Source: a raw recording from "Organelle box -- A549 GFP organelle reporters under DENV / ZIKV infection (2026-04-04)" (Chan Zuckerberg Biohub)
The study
Live A549 human lung adenocarcinoma cells, each well carrying one GFP-tagged organelle marker, were imaged in 3D every 6 h on a spinning-disk confocal under three conditions: uninfected, Dengue-virus-infected and Zika-virus-infected. The collection allows organelles to be compared across conditions; for this marker there is one well per condition.

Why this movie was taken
It is one of 8 fields from the Zika well (A3), not chosen for what it shows. Left panel: GFP-tagged LAMP1, a lysosome marker, as a maximum projection that may not span the cells' whole depth, with gamma 0.7; the brightest parts can saturate. Right panel: the same field in label-free phase, one plane. Scale 0.352 µm per pixel. There are only 5 frames, at 0, 6, 12, 18 and 24 h after the first; filming began a few hours after virus was added, exact delay and dose not given. No channel reports which cells are infected. Cells can move, divide or detach unseen between frames. Bleaching, drift and focus are uncorrected. Fields of one well may overlap and are not independent replicates. Dengue and uninfected movies share the display settings.

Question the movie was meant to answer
Do the LAMP1 signal and the cells' number, shape or arrangement change over 24 h in the Zika well, and does any change differ from the uninfected and Dengue wells?

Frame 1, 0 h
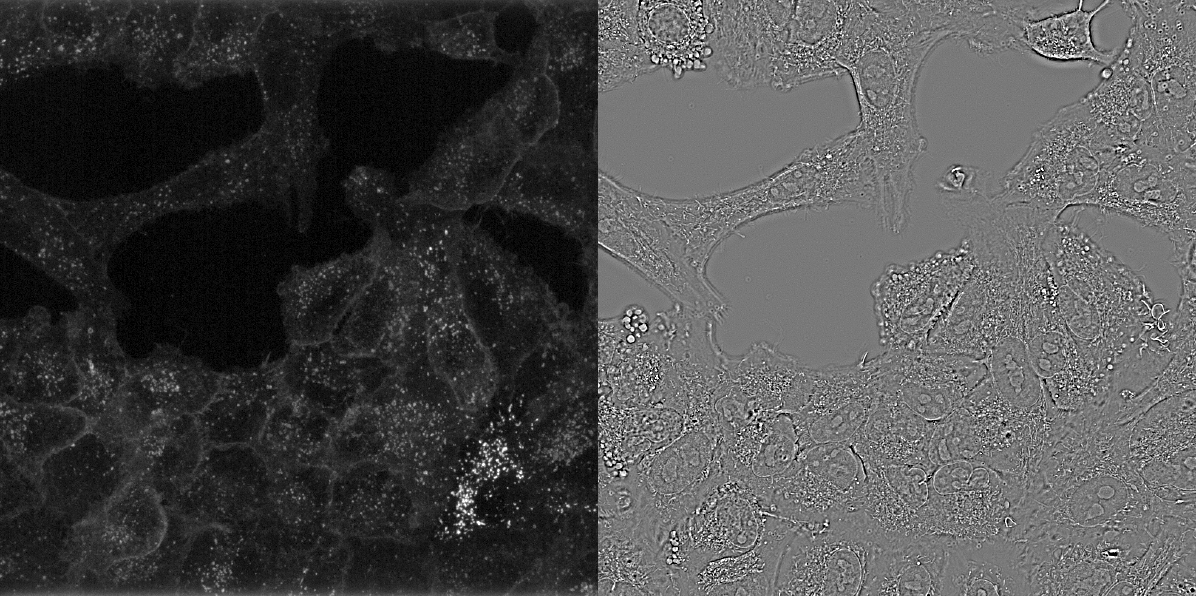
These A549 cells form a patchy epithelial sheet, and GFP-LAMP1 marks the membranes of their late endosomes and lysosomes, the acidic compartments that digest endocytosed and autophagic cargo. New LAMP1 leaves the Golgi and reaches lysosomes directly or by way of the cell surface. In other work, Zika enters by endocytosis, fuses from acidified endosomes, and then replicates on remodelled ER, so infection could alter lysosome number, position or turnover, and later kill cells. The movie asks whether that happens here over 24 h.

At this first time point, hours after virus was added, most cells look intact: they are flat and attached, with clear nuclei and nucleoli, and stretched cells bridge the cell-free gaps. Their lysosomes are small, separate puncta scattered through the cytoplasm and sparing the nuclei. Faint LAMP1 along cell borders suggests a surface pool, perhaps enlarged by tagged-protein expression. One cell low in the sheet has far brighter, crowded puncta, more likely higher expression than infection, though neither can be tested here. A few cells carry clusters of round vesicles or blebs, and one beside a gap is compact and retracted, which suggests stress in a minority. Without an infection reporter, none of this can be assigned to Zika; this is the baseline.

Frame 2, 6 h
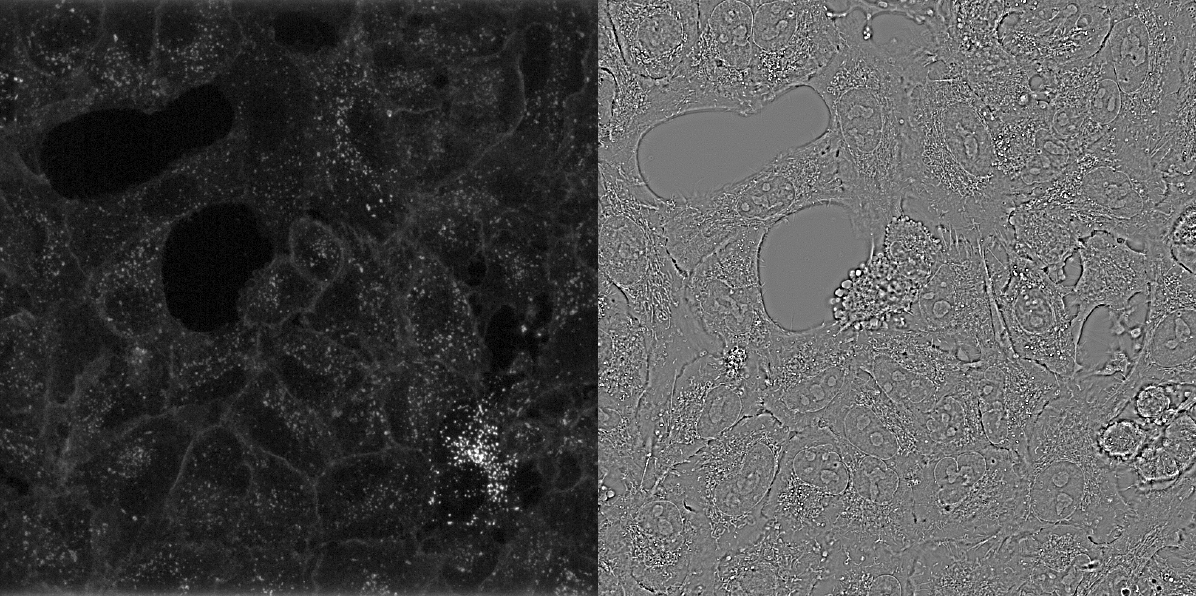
The sheet is closing its gaps: over 6 h the cells spread and moved into most of the free space, cutting it from about a fifth of the field to about 6%. The upper right opening is now only a small gap at the top, and two main holes with smooth, rounded edges remain, each somewhat over 1,000 µm². The bridging cells have broadened, and probably lamellipodial crawling, perhaps with contractile actin at the margins and some division, drives this. Such spreading argues against widespread cell damage so far.

Lysosomes in most cells remain separate puncta, with no obvious field-wide swelling or clustering. The brightest cell persists; its lysosomes still cap one nucleus, but are packed more tightly and now run down the opposite flank. At the edge of one hole, two compact cells, at least one heavily blebbed, hold their lysosomes centrally, which may simply follow from rounding.

Near the brightest cell, several cells are now rounded, and a debris-containing gap lies above them. At least one is outlined by surface LAMP1 and still holds ordinary puncta, so rounding has not meant loss of lysosomes. Local stress, early death or rounding for mitosis are all plausible, but Zika cannot be singled out as the cause.

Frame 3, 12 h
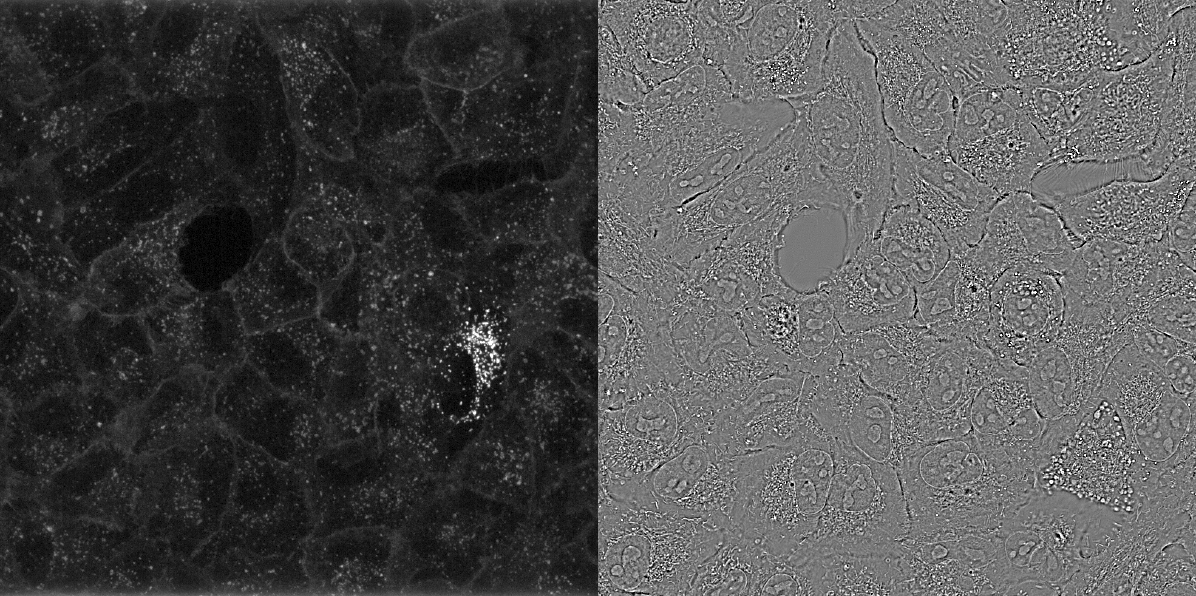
The sheet keeps sealing: over these 6 h cells have covered the upper left opening, part of it only with a thin, organelle-poor lamella that carries faint LAMP1, and have shrunk the central hole from over 1,000 to about 500 µm², while the debris-containing gap has filled. A narrow gap near the upper right, crossed by fine strands, lies where the sheet was continuous at 6 h, so neighbours have probably pulled apart there, leaving retraction fibres.

The blebbing, compact pair at the central hole is no longer evident, and flatter cells with clear nuclei occupy that place. They may have respread, for instance after division, or been replaced, so blebbing there need not have meant death. The rounded cells near the brightest cell are also gone, their fate unseen.

The brightest cell has probably migrated about 36 µm up the sheet, its lysosomes now lining one long side of the nucleus. Elsewhere lysosomes remain dispersed puncta. A triangular cell low on the right, and a broader one near the top, are studded with round bodies. In the triangular cell these crowd the margin while its LAMP1 puncta cluster more centrally, so they are not obviously lysosomes; surface blebs, lipid droplets or vacuoles are possible. Zika can cause vacuolation in other cell types (PMC7697661), but similar cells occur in uninfected fields of this collection, so they are no sign of infection by themselves.

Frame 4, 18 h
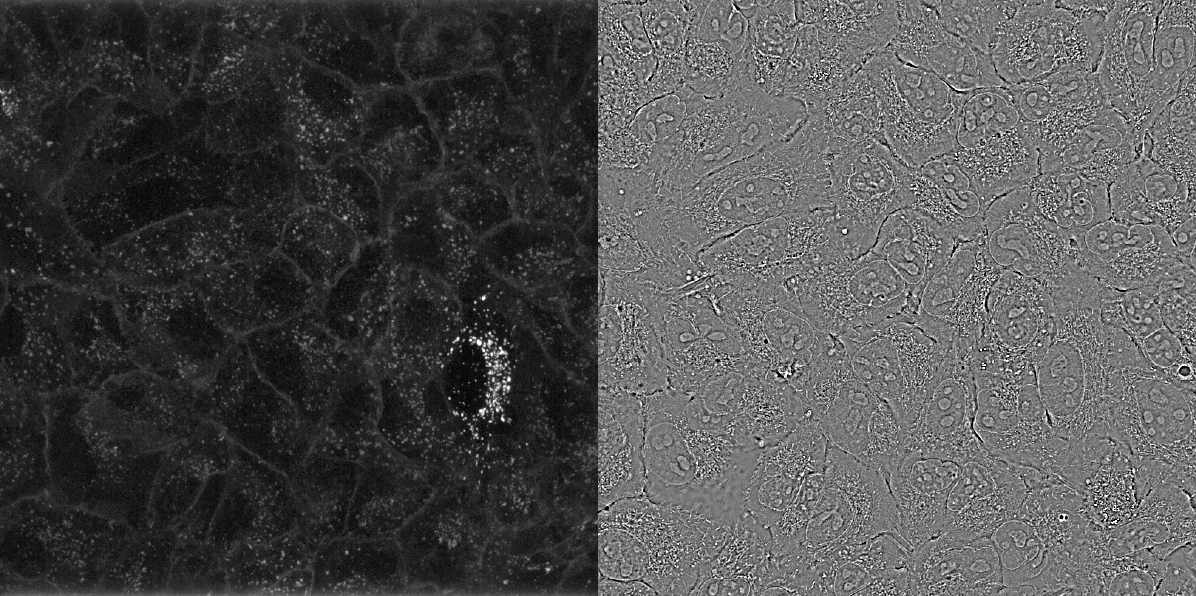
The epithelial sheet is now confluent: over these 6 h neighbouring cells covered both the rounded central hole, about 500 µm² at 12 h, and the narrow strand-crossed gap. The pulling apart suggested at 12 h was therefore temporary at most; those strands may equally have been protrusions bridging the gap. Crawling and spreading, possibly with unseen divisions, probably closed these spaces. Most cells remain flat with clear nuclei and nucleoli, so widespread killing is not evident.

LAMP1 now outlines borders in the newly closed regions as it already did wherever cells touched. The length of visible border per area of cells has not clearly risen since 0 h, so this follows from more cells abutting rather than from an evident gain of surface LAMP1. Lysosomes elsewhere remain dispersed puncta. In the brightest cell they have spread into a broader arc around an oval, intact nucleus, consistent with repositioning rather than lysosome loss.

A smaller cell about 10 µm from where the triangular cell lay, filled with similar granules and vesicles and with a similar central cluster of LAMP1 puncta, is probably the same cell, contracted but still attached.

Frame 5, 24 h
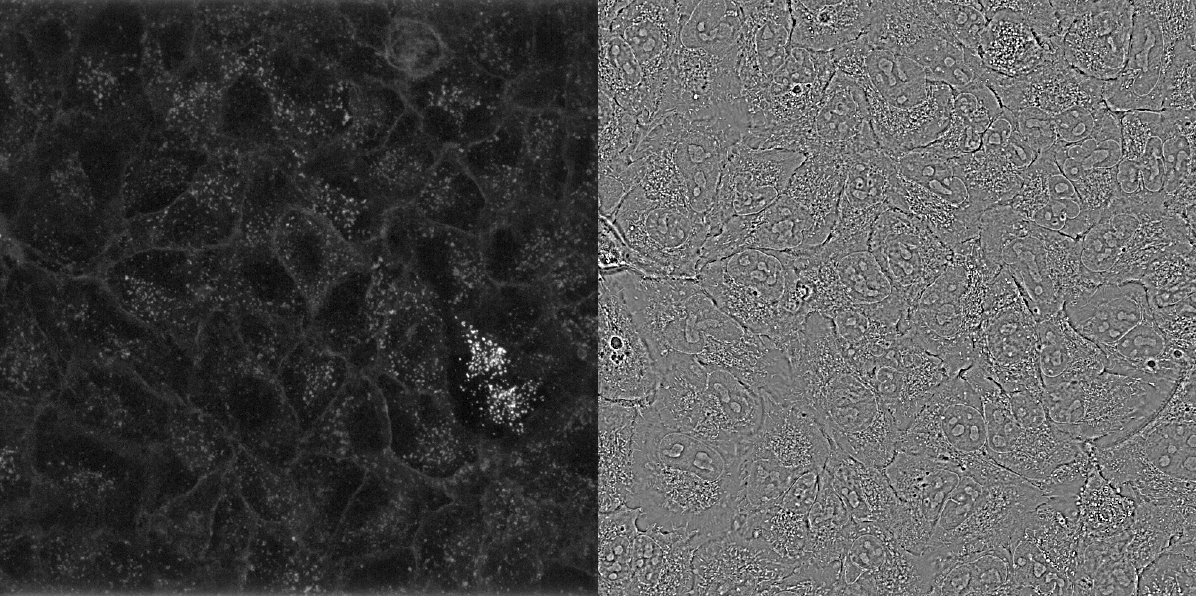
The sheet stays confluent and mostly healthy-looking at 24 h, its cells continuing to shift and pack together; most remain flat with clear nuclei, so widespread killing is still not evident. About 60 or more nuclei now fill the field, against roughly 35 to 40 at 0 h, a larger rise than the gain in covered area, so division, inward migration or both have added cells.

The brightest cell has probably divided. Its lysosomes have changed from an arc around one large nucleus to two adjacent clusters about 18 µm apart, each beside its own smaller nucleus, and together almost as bright as the single arc at 18 h. Mitosis itself was not seen, and the border between the two is faint, so one binucleate cell remains possible. Elsewhere, lysosomes remain small puncta, gathered into slightly tighter patches in several cells. Dynein-driven inward transport or crowding could do this, though the change is slight.

A few cells look contracted. Near the top, a granular cell, probably the broad one that was still flat at 18 h, is now compact, with hazy LAMP1 across it, perhaps because its membranes overlap in projection. At the left edge, a phase-bright cell sends a taut process into the sheet, and the vesicle-filled cell low on the right persists. None of these can be assigned to Zika.

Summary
Lysosomes digest endocytosed and autophagic cargo, and motors move them along microtubules while the A549 cells crawl, spread and pack into an epithelial sheet. At 0 h gaps took up about a fifth of the field, and the cells' GFP-LAMP1 lysosomes were scattered puncta. By 6 h spreading had cut free space to about 6%, mainly two smooth, rounded holes. At 12 h one round hole of about 500 µm² and a narrow strand-crossed gap were left, and thin lamellae had covered the upper left; by 18 h the sheet was confluent and stayed so at 24 h. Crawling, perhaps with margin contractility and unseen divisions, probably drove closure.

Blebbing, rounded or vesicle-filled cells appeared locally, but most cells kept clear nuclei. LAMP1 marked borders wherever cells touched, from 0 h on, and puncta formed slightly tighter patches in several cells by 24 h. One very bright cell, presumably the same throughout, kept its lysosomes beside one nucleus from 0 to 18 h, tightly packed at 6 h and in a broad arc at 18 h. At 24 h they formed two clusters beside two smaller nuclei, so it probably divided.

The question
This movie answers the first part. Within this field, gaps closed by 18 h, stretched cells became packed neighbours, and visible nuclei rose from roughly 35–40 to 60 or more, by division, inward movement or both. LAMP1 changed little: puncta density and mean signal per area of cells stayed within about 10%, with no field-wide swelling, loss or obvious bleaching. No widespread killing was evident, though detached cells could be missed. In other work, wild-type A549 confluency was unaffected after six days of low-dose Zika infection (PMC7349056), so an intact sheet does not show that infection failed.

Compared with two uninfected and two Dengue fields, nothing here is distinctive. Gaps shrank in all of them, from about 30–35% to 0–6%; this field and a second Zika field began denser and closed fully. Bleb-studded cells, rounded cells and occasional very bright cells also occur without virus. Puncta density held in one uninfected field but fell by nearly half in the other, so fields of one well differ more than the conditions do. With one well per condition and infection unreported, a small or rare Zika effect cannot be excluded.

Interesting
1. LAMP1 marks the borders between touching cells in every condition. This could be a surface pool from biosynthetic traffic through the plasma membrane, the main route of new LAMP1 in other work (PMC13193097), made visible by tall apposed membranes. Total outlined border grew as the sheet closed, but border per area of cells did not clearly rise. Surface-label LAMP1 without permeabilising cells, at matched densities, with and without virus.

2. A triangular cell at 12 h was studded with round bodies, crowded at its margin while LAMP1 puncta clustered centrally; probably the same cell, smaller, persisted to 24 h. They may be surface blebs, lipid droplets or ER-derived vacuoles. I am confident of the bodies, but not of their identity, and uninfected fields hold similar cells. Stain neutral lipid, ER and Zika antigen, and image every few minutes.

3. The brightest cell's lysosomes ended as two clusters, each beside its own nucleus, with almost the same combined brightness as before. Division sharing them between daughters is the likeliest reading; a single binucleate cell is the alternative. Track a nuclear marker at short intervals, and compare cells across LAMP1 expression levels, since overexpression may itself alter positioning.

